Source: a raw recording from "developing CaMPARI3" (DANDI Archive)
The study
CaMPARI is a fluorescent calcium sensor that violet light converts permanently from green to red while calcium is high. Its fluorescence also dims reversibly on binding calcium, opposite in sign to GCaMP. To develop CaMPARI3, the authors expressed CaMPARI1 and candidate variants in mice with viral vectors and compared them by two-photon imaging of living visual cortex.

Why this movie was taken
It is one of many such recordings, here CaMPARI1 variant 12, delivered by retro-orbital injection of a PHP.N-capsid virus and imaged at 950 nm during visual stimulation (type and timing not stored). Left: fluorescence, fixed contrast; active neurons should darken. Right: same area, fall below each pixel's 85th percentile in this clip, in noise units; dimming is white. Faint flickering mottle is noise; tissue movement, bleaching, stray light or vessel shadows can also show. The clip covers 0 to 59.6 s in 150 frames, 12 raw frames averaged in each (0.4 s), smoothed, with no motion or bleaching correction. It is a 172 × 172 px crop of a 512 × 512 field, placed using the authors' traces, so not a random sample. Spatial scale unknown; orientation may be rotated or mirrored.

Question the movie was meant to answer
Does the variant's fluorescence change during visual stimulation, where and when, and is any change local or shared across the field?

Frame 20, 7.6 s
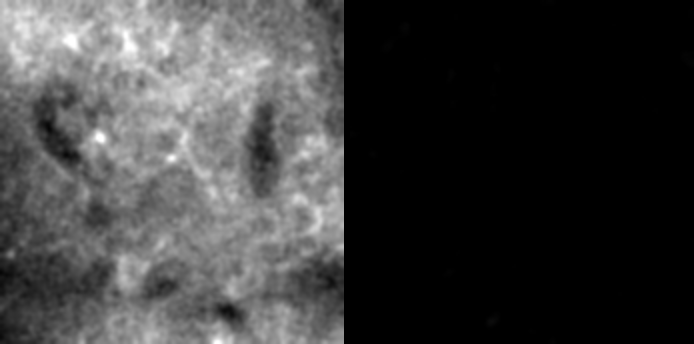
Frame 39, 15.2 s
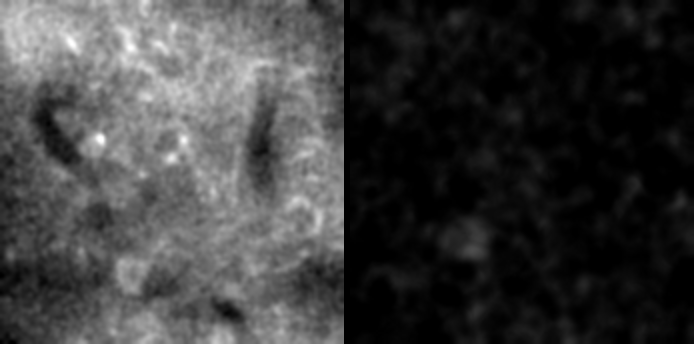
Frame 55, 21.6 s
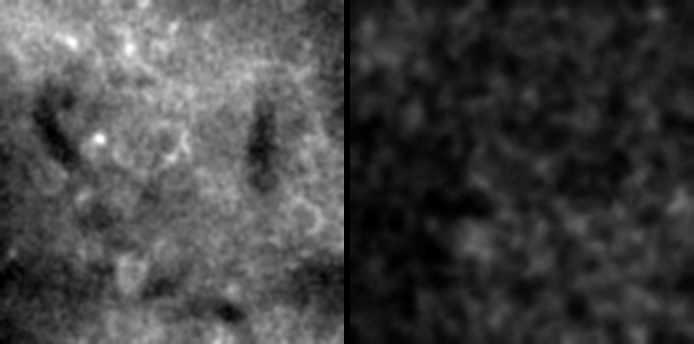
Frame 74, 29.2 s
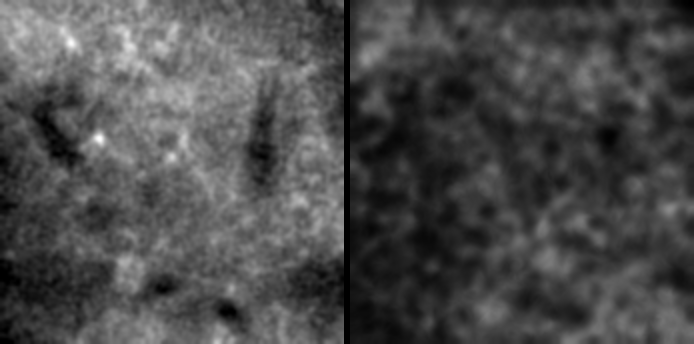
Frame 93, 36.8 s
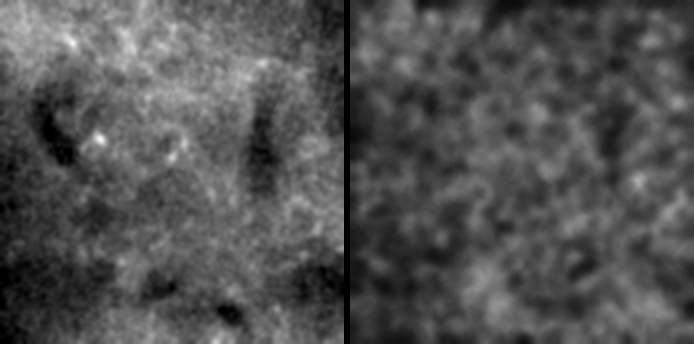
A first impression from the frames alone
A weakly labelled cell-sized site dims, recovers and dims again while its bright neighbour stays quiet. Seen: the site separates from the fading field by 15.2 s, dominates the dimming map at 16.8 s, is weaker at 18.4 s and gone by 20.4 s, then returns faintly at 21.6-22.0 s. By the earlier notes it fell about 13%, then about 5%. Known: calcium-bound CaMPARI dims reversibly, whereas irreversible bleaching would not recover at one place within seconds. Inference: a neuron with low expression or raised resting calcium probably fired in two or more bouts, then stayed silent for about 35 s. If stimuli continued, that silence would suggest stimulus selectivity, adaptation or spontaneous firing. The site is weakly labelled, so an analysis that picks bright cells could miss it.

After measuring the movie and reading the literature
One faint cell dims, partly recovers, dims again
In one clip, one faintly labelled cell in mouse visual cortex dimmed by about 12%, partly recovered, dimmed again by about 6% and then fully recovered, all within about 10 seconds, which is what this calcium sensor is expected to show when a neuron is briefly active.

No calcium-insensitive label, stimulus timing or z-stack exists here, so cause and drive are untested. What can be shown concerns one cell in one of six movies.

CaMPARI loses green fluorescence when calcium binds it, so an active neuron should darken and recover. One faint, cell-sized patch does this. It falls 12.4% relative to its surroundings at 17.2 s, climbs to -3.1% at 20.0 s, falls to -6.3% at 21.2 s and is back by 23.6 s. The next deepest separate site reaches -4.8% and the highest rise +5.0%. The parts of the patch darken together and a thin rim outside changes by 2.6%. Lateral movement was at most 0.35 px and correcting it changes nothing.

The first reader's description needs correcting. The cell had not recovered between dips. The first dip has a shoulder near -6%, but model comparison supports only "at least two" bouts. The bright neighbour is quiet during the event, yet falls by up to 6.2% later in the clip. Silence after 24 s excludes only events as large as the second dip.

Some measurements fit less well. The whole field dips by about 1% and 0.7% near the cell's two minima, and a dark profile beside the cell brightens by 4.9%. The field dips are too small to cause the event, and their link to it is not significant (p=0.19).

Recovery excludes bleaching and the sharp cell shape argues against a shadow, leaving calcium entry in one active neuron as the best explanation. This is inference from known sensor behaviour. A published protocol of 4 s gratings in eight directions with 4 s gray would last 320 s, like this 321 s recording, and would make long silence ordinary for a tuned cell. But no 8 s rhythm was found and the two onsets are not 8 s apart.

The suggestion that this cell would be overlooked is not supported: it is as bright as its surroundings (0.999), above a published 90% threshold, and the crop was chosen from a dip in the authors' traces.

Comparable dips stand clear of equal-sized rises in only 2 of 5 other movies, all selected for dips. The nearest paper opened, PMC9871923, reports a median CaMPARI1 response of -0.105 in mouse visual cortex; the size match is rough because the detector offset is unknown. Averaging and smoothing could not create the event, though excerpting selected it. What is left as new is only the variant and the systemic virus, in one cell. This is an ordinary example of the sensor working.

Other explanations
1. Axial or local tissue movement (about 4%). Against: lateral shifts at most 0.35 px and adjoining bright soma within 2% during the event. For: no calcium-insensitive label, and the field dips about 1% near both minima.

2. Bleaching (<1%). Against: recovery by 23.6 s.

3. Vessel or blood-volume shadow (about 2%). Against: sharp cell shape, rim only -2.6%. For: the small field dips.

4. Calcium change in another cell type, such as an astrocyte (about 3%). Not tested; no cell-type marker and the promoter is not stored in the record.

5. Two overlapping cells (about 5%, compatible with the calcium explanation). Against: all thirds show both dips. For: the left third barely recovers between them (-4.9% to -4.6%), within its larger noise.

6. Field-wide signal as main cause: rejected on size (about 1% vs 12%). Coupling to the field: correlation 0.64 over frames 34-62, but -0.38 in frames 63-145 and circular-shift p=0.19, so not shown.

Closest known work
Nearest: PMC9871923 (opened). CaMPARI1 and CaMPARI2 neurons in mouse V1, 950 nm, 30 frames/s, dim during drifting gratings; median CaMPARI1 peak -0.105; fraction tuned 0.125. Same: sensor family, region, excitation, sign and size. Differs: original CaMPARI1, local virus, stimulus-aligned, motion- and bleaching-corrected. Left as new: only variant 12 and systemic PHP.N virus as conditions, in one cell; no new biology.

PMC6202339 (opened): CaMPARI2 in mouse V1, 950 nm, single-cell traces by the caption of Fig. 4b, >90% of neuropil inclusion rule. Differs: CaMPARI2, local virus.

PMC10570384 (opened): CaMPARI2 photoconversion snapshots, including PHP.N virus; no passage on dimming found with the words searched.

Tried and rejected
Motion: registration changes nothing. Two cells: thirds broadly agree. Field-wide cause: too small, coupling not significant. Stimulus rhythm: folding at 8 and 12 s explained 6% and 13% of variance, no more than neighbouring periods. Same cell at 90 um: correlation peaks no higher than for other animals. Three separate bouts: suggested by deconvolution but not established by model comparison. Repeats in 5 of 5 movies: withdrawn, since rises were as large as dips in 3 of 5.

Could processing create it? Temporal smoothing (0.4 s) and 12-frame averaging blur steps but cannot create a 10 s local dip. The right panel's per-pixel baseline was not used; I measured the left panel after inverting its display curve, with 0.3% of pixels clipped. Excerpting selected a strong dip by design, so its prominence is not a sample of the field. Unknown detector offset affects the percentage: subtracting 200 or 285 units makes the peak dip -23% or -40%, so comparison with published sizes is rough. A check failed for a missing module and was rerun as a check.

